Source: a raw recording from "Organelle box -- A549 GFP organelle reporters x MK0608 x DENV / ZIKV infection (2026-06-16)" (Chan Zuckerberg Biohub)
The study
Live A549 human lung adenocarcinoma cells carrying one GFP organelle marker and one mCherry virus reporter are filmed with or without dengue or Zika virus, and with MK-0608 (an inhibitor of viral genome replication) or its solvent DMSO.

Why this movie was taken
It is one field of well B4, uninfected with 30 uM MK-0608, a drug-only control for the Zika arm; other wells with this marker are uninfected with DMSO, or Zika-infected with DMSO or MK-0608. Top left: GFP-SEC61B (endoplasmic reticulum). Top right: label-free phase, one plane. Bottom left: mCherry pAL17, a ZIKV translocation sensor; from general knowledge, such sensors are anchored in the endoplasmic reticulum and enter the nucleus once cut by viral protease. Bottom right: merge, GFP green, mCherry magenta. Spinning-disk confocal, 0.353 µm per pixel. Only 4 frames, at 0, 6, 12 and 18 h after the first; time of drug addition is not stated. GFP is a maximum projection that may not span the cells' depth. Fluorescence is reduced in size, gamma 0.7, fixed contrast, and may saturate; bleaching, drift and focus are uncorrected. Cells can move, divide or detach unseen between frames.

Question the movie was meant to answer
Without virus but with MK-0608, what do the cells, the endoplasmic reticulum marker and the sensor look like over 18 h, and does anything change?

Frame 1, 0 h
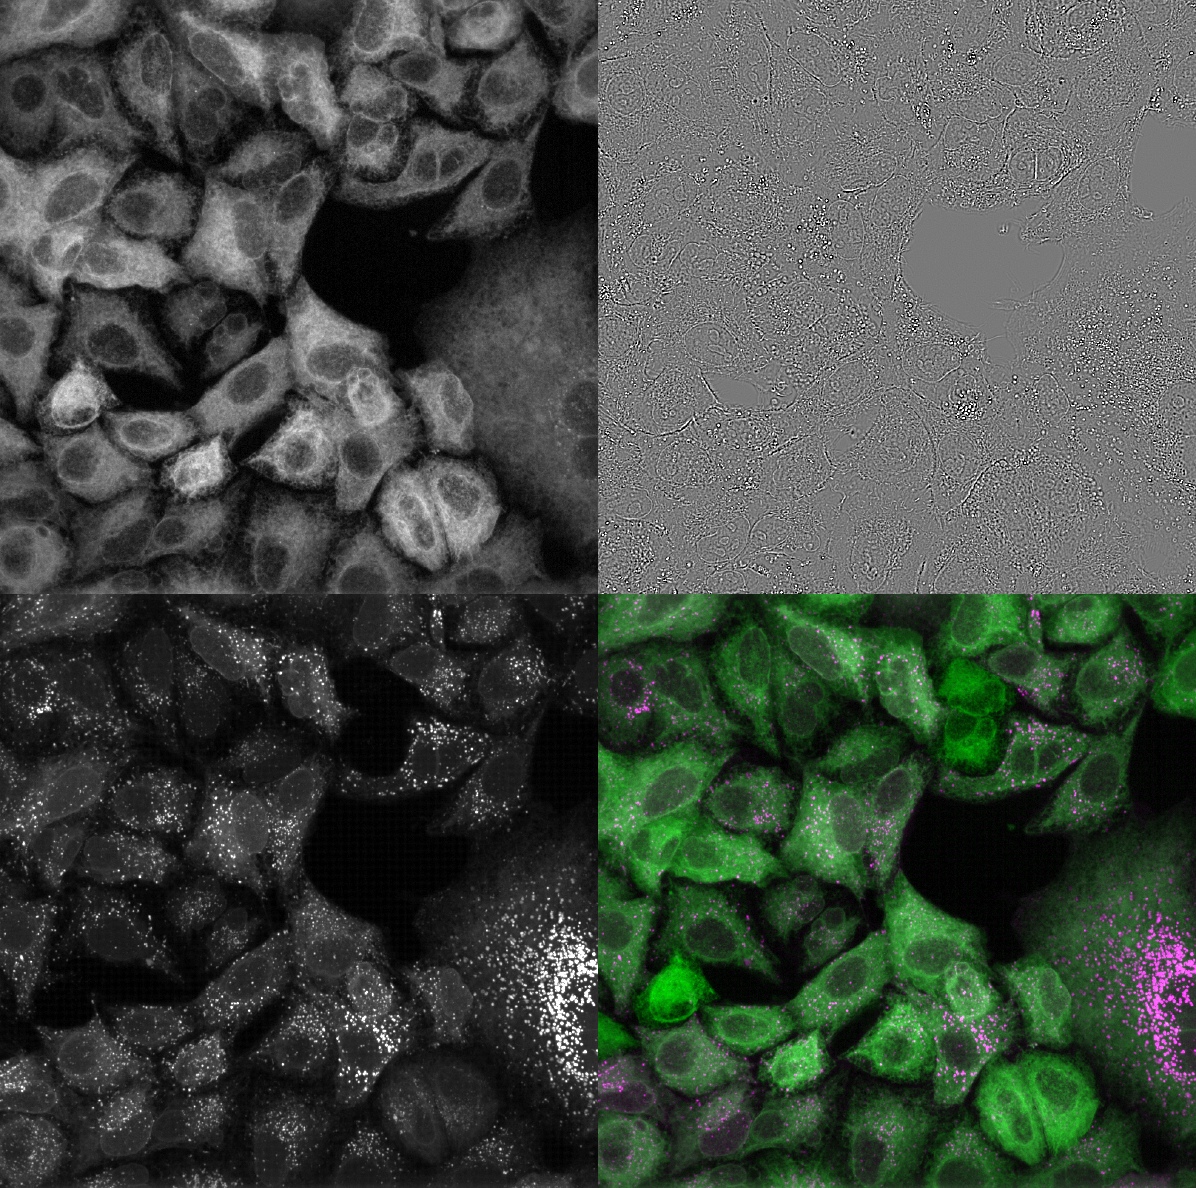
These are A549 lung carcinoma cells carrying GFP-SEC61B, a small subunit of the translocon through which new proteins enter the endoplasmic reticulum (ER). The ER is continuous with the nuclear envelope, so the marker fills the cytoplasm as a fine mesh, densest near the nucleus, and rims dark nuclei. The sensor should stay tethered to ER until Zika protease, itself at the ER, cuts it and frees mCherry for the nucleus. MK-0608 is a nucleoside analogue aimed at the viral polymerase. With no virus here, the field tests whether the drug or time alone alters ER, sensor or growth.

At the start the cells form a healthy-looking, spread sheet with a few bare gaps, about a tenth of the field, and ER is reticular without obvious collapse or large vacuoles. Cells differ widely: one enormous, flattened cell, probably polyploid or senescent-like, borders the largest gap; some cells already hold lobed or multiple nuclear profiles; and several SEC61B-positive cells, one of them very bright, show almost no sensor. The sensor appears as a dim haze plus bright puncta, heaviest in the giant cell; these are probably lysosomes, where mCherry keeps its fluorescence despite the acid (PMC11864615). Some nuclei already match or slightly exceed their cytoplasm in sensor signal, so without protease there is a nuclear background, and nuclear signal alone cannot be read as infection.

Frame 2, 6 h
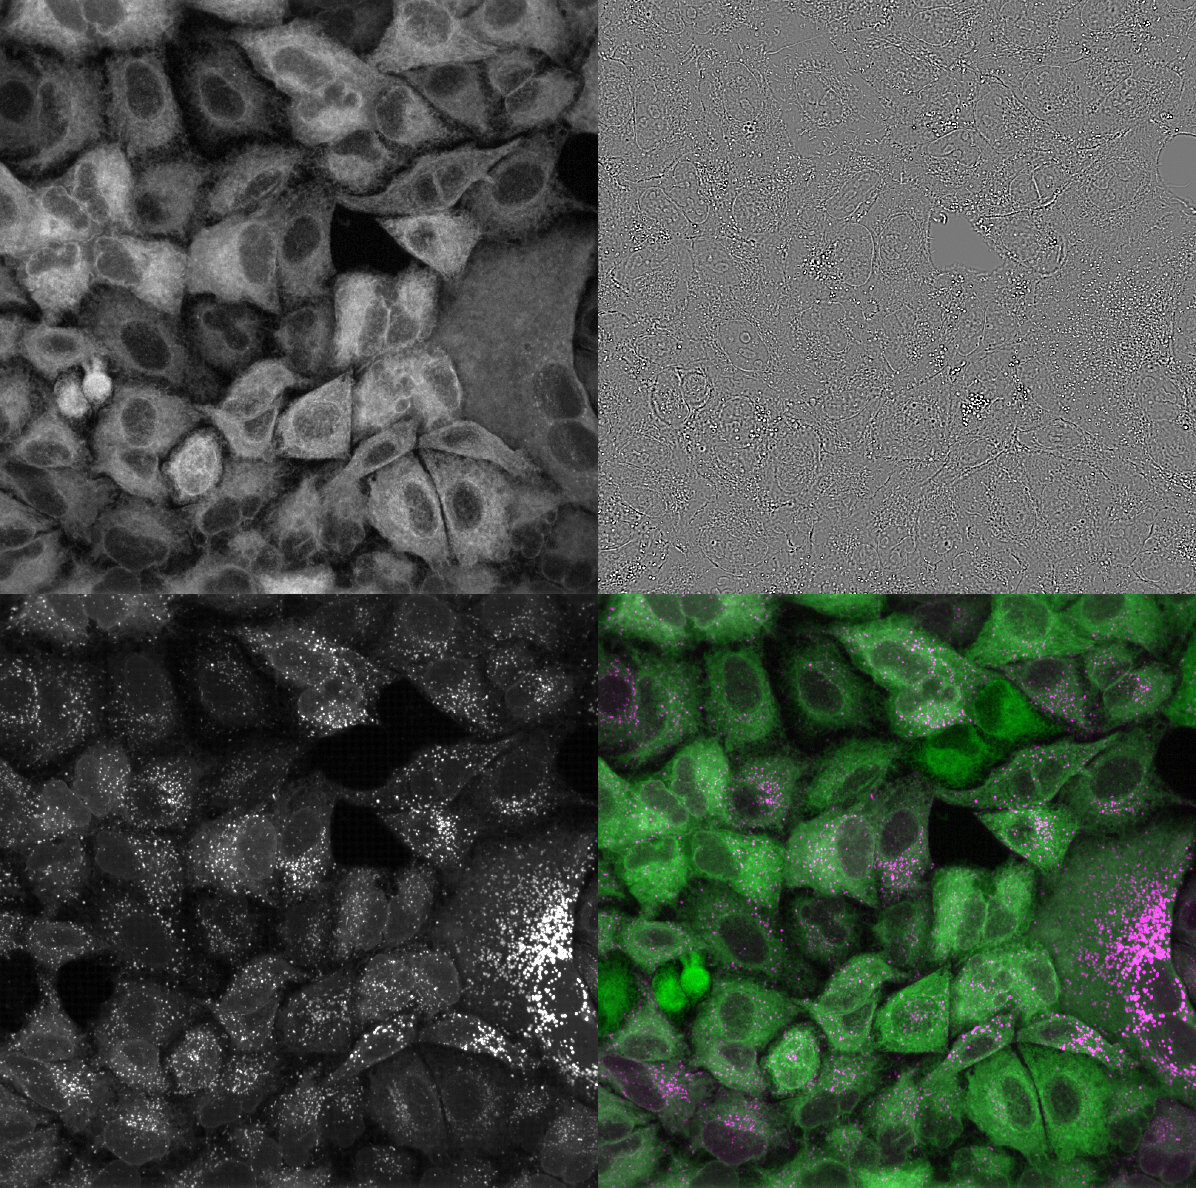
The epithelial sheet is still growing and migrating in MK-0608: cells have shrunk the central gap from about 2,200 to 420 µm² and sealed the crevice to its lower left, probably by crawling into free space as well as dividing. More cells now share the field, several as closely matched neighbours, such as the pair at the gap's lower edge, though no mitosis was caught. The compact, SEC61B-bright, sensor-poor cell on the left has probably been replaced by the two small bodies there. Both lack sensor as it did, and their bright ER together covers about the same area as its own, which fits fresh daughters, though a dying cell is not excluded. The domed pair near the giant cell has flattened and its SEC61B signal has dimmed by about a fifth, probably because the same ER is now spread thinner.

ER remains a fine mesh with clear nuclear rims. The sensor still sits in puncta, clustered beside the nucleus in some cells, without a general nuclear shift. The sensor-poor pair above the gap stays sensor-poor, suggesting stable differences in expression.

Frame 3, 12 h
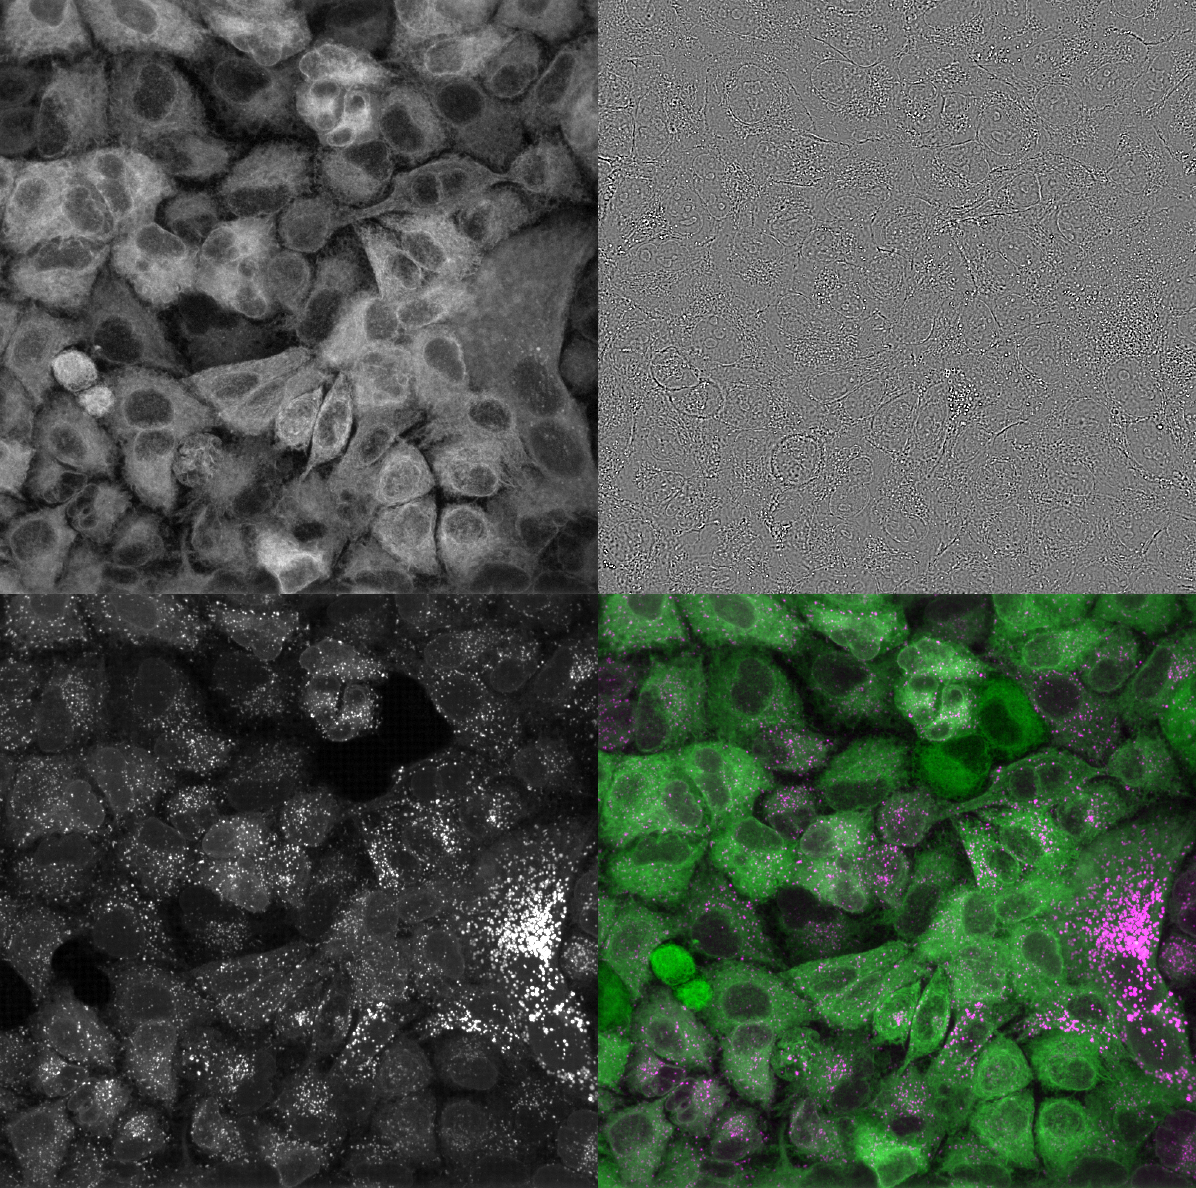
The sheet has become confluent: cells have covered both the central window and the bare patch at the right edge, so migration and probably proliferation continue in MK-0608. The flattened pair beside the giant cell has given way to four smaller cells with the same ordinary sensor haze and few bright puncta. A549 cells double in about a day in other work (PMC7781920), so these two were probably well into interphase at 0 h and divided in the same interval, as sisters often do. The triangular cell beside the former window and a SEC61B-bright, four-sided cell below it have each been replaced by two matched neighbours. All these fit division between frames. The giant cell has narrowed as neighbours press against it.

The two compact SEC61B-bright bodies are still rounded 6 h on, slow for daughters to respread; but both keep their ER signal and one has enlarged, so death is not shown. A cell below them now has a sharp round outline, dimmer patchy ER and no clear nuclear rim, which fits mitotic rounding at least as well as failure. The lobed cell above the sensor-poor pair has drawn into a tighter, brighter cluster with a cleft through it, so it may now be more than one cell. Several nuclear profiles were present before, so they are not a new stress sign.

Most ER remains reticular, and the sensor stays punctate without a general move into nuclei, as expected without viral protease.

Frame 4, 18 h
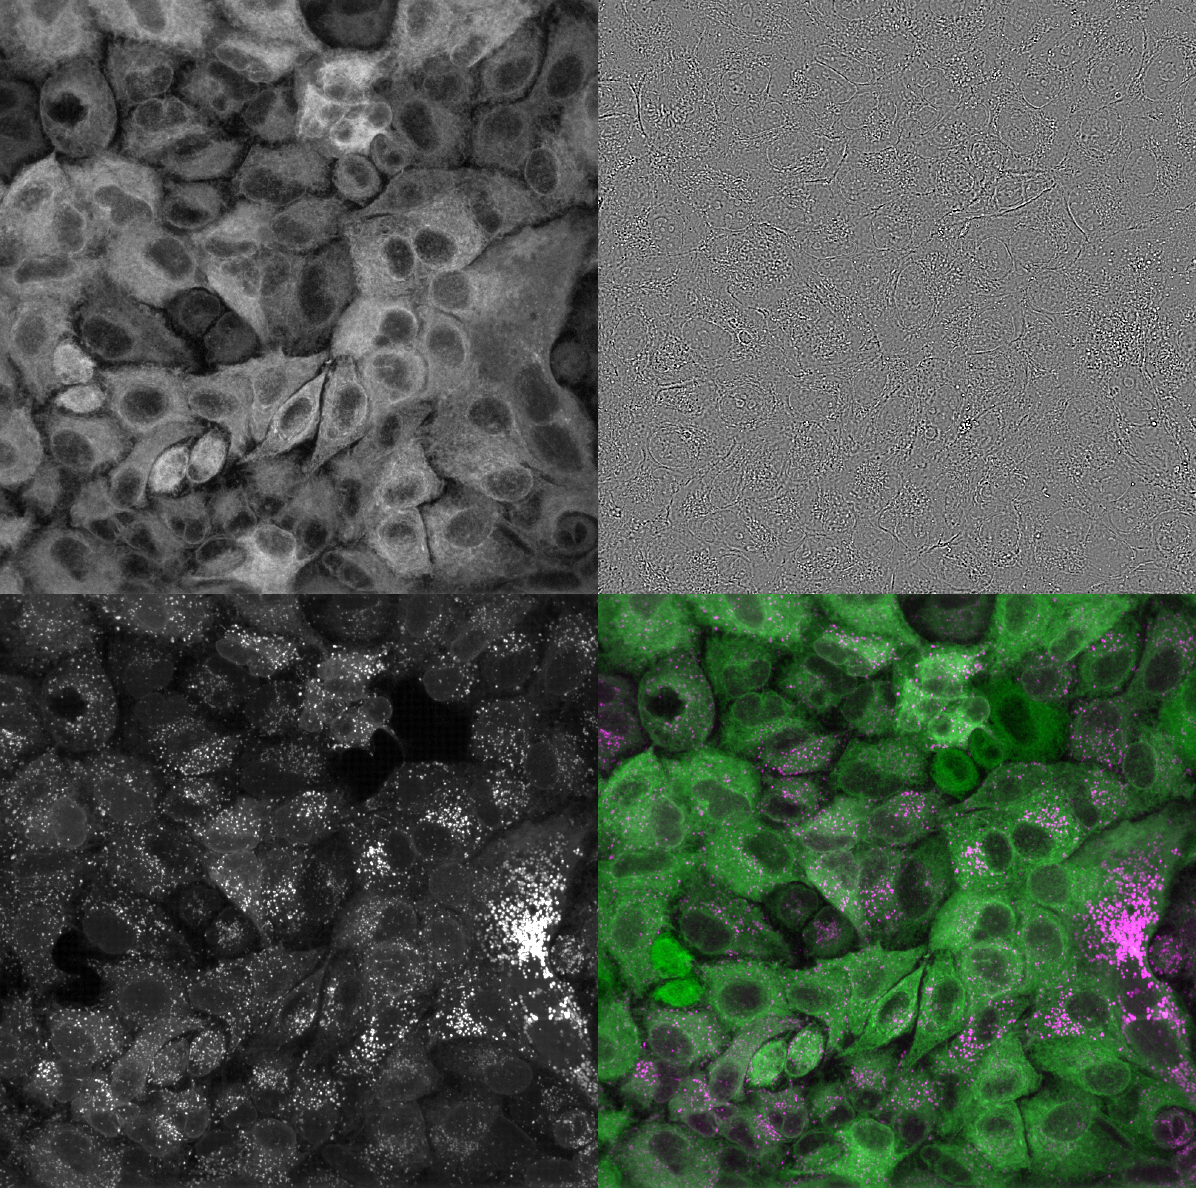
The cells are still dividing at 18 h in MK-0608. Near the upper left edge, a cell has rounded up around an irregular mass that excludes both SEC61B and sensor. These are probably condensed chromosomes after nuclear envelope breakdown, the clearest sign of mitosis here. The rounded, patchy cell of 12 h was probably mitotic too, since two compact, matched cells now occupy its place. The lower sensor-poor cell beneath the lobed cell, and a SEC61B-dim cell near the centre, have each given way to two smaller cells of similar brightness, suggesting that daughters inherit their parent's expression level. Below the giant cell a small round cell holds two dark nuclear masses; it could be finishing division or enclosed by a neighbour, and one frame cannot tell.

The two compact bodies at left have become angular, so slow respreading is possible, though their fate is unclear. The lobed cluster still holds several nuclear profiles.

Most ER remains reticular. Sensor puncta gather beside nuclei, most densely in the giant cell, with no general nuclear shift. So with the drug this field shows no obvious ER collapse, sensor release or growth arrest, but subtler slowing needs the DMSO well.

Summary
These A549 cells carry SEC61B, a translocon subunit marking the ER and the nuclear envelope continuous with it, and a sensor that should stay ER-tethered unless Zika protease cuts it. At 0 h they formed a spread sheet with bare gaps over about a tenth of the field, reticular ER and clear nuclear rims. By 6 h they had shrunk the central gap from about 2,200 to 420 µm², and by 12 h they had closed it, probably by migrating and dividing. Between 6 and 12 h the pair beside the giant cell became four, and two other cells near the former gap were each replaced by matched pairs. By 18 h the rounded, patchy-ER cell of 12 h had given way to two compact cells, and another rounded cell held an irregular mass excluding both markers, probably mitotic chromosomes. The sheet ended crowded with smaller cells. ER stayed mostly reticular, and the sensor stayed as haze plus puncta, probably lysosomal, with no general move into nuclei. One cell with several nuclear profiles from the start drew into a tighter, cleft cluster between 6 and 12 h.

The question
Largely answered for gross effects. In 30 µM MK-0608 without virus, the cells went on spreading and dividing (0, 6 and 12 h for gap closure; 6 to 18 h for division). ER kept its mesh and nuclear rims in all four frames, and the sensor showed no population-wide nuclear shift. What changed was mainly density and cell shape, as expected of a growing culture. Other fields support this: a second field of this well and two uninfected DMSO fields also filled their gaps and kept punctate sensor and reticular ER, and the DMSO fields too contain multinucleate or lobed-nucleus cells, so those are not a drug effect. In a Zika-infected DMSO field many nuclei filled with sensor by 12 h and bright SEC61B masses formed beside nuclei, so neither change would have been missed here. Some nuclei matched their cytoplasm in sensor signal from 0 h, so there is a protease-independent background. These few fields at 6 h intervals, starting at different densities, cannot exclude slower growth, mild ER stress or rare death, and unknown drug timing leaves 0 h unsuitable as a pre-drug baseline.

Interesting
Sensor expression looks heritable: sensor-poor cells gave way to sensor-poor pairs (beneath the lobed cell by 18 h; at left by 6 h). Sensor-poor cells also occur in DMSO, which suggests lasting loss or silencing of the sensor independent of the drug, leaving cells blind to infection. Moderately sure; frequent imaging for lineages, then sorting and measuring transgene copies and mRNA, would test it.

The giant cell, apparently with two nuclei, carries the densest sensor puncta, and these gathered more tightly between 6 and 18 h (median distance from their centre about 14 to 9 µm). It may be a polyploid or senescent-like cell accumulating undegraded mCherry in lysosomes. Fairly sure of the gathering, unsure of the cause, and the narrowing of the cell itself may contribute; LAMP1, DNA and senescence staining would help.

The two compact, SEC61B-bright bodies at left were still rounded at 12 h, then became angular. They could be daughters slow to respread or poorly attached cells; their persistence, and the enlargement of one by 12 h, argue against rapid lysis. Low confidence; imaging every 10 minutes with a caspase reporter and a DNA dye, with and without drug, would decide.

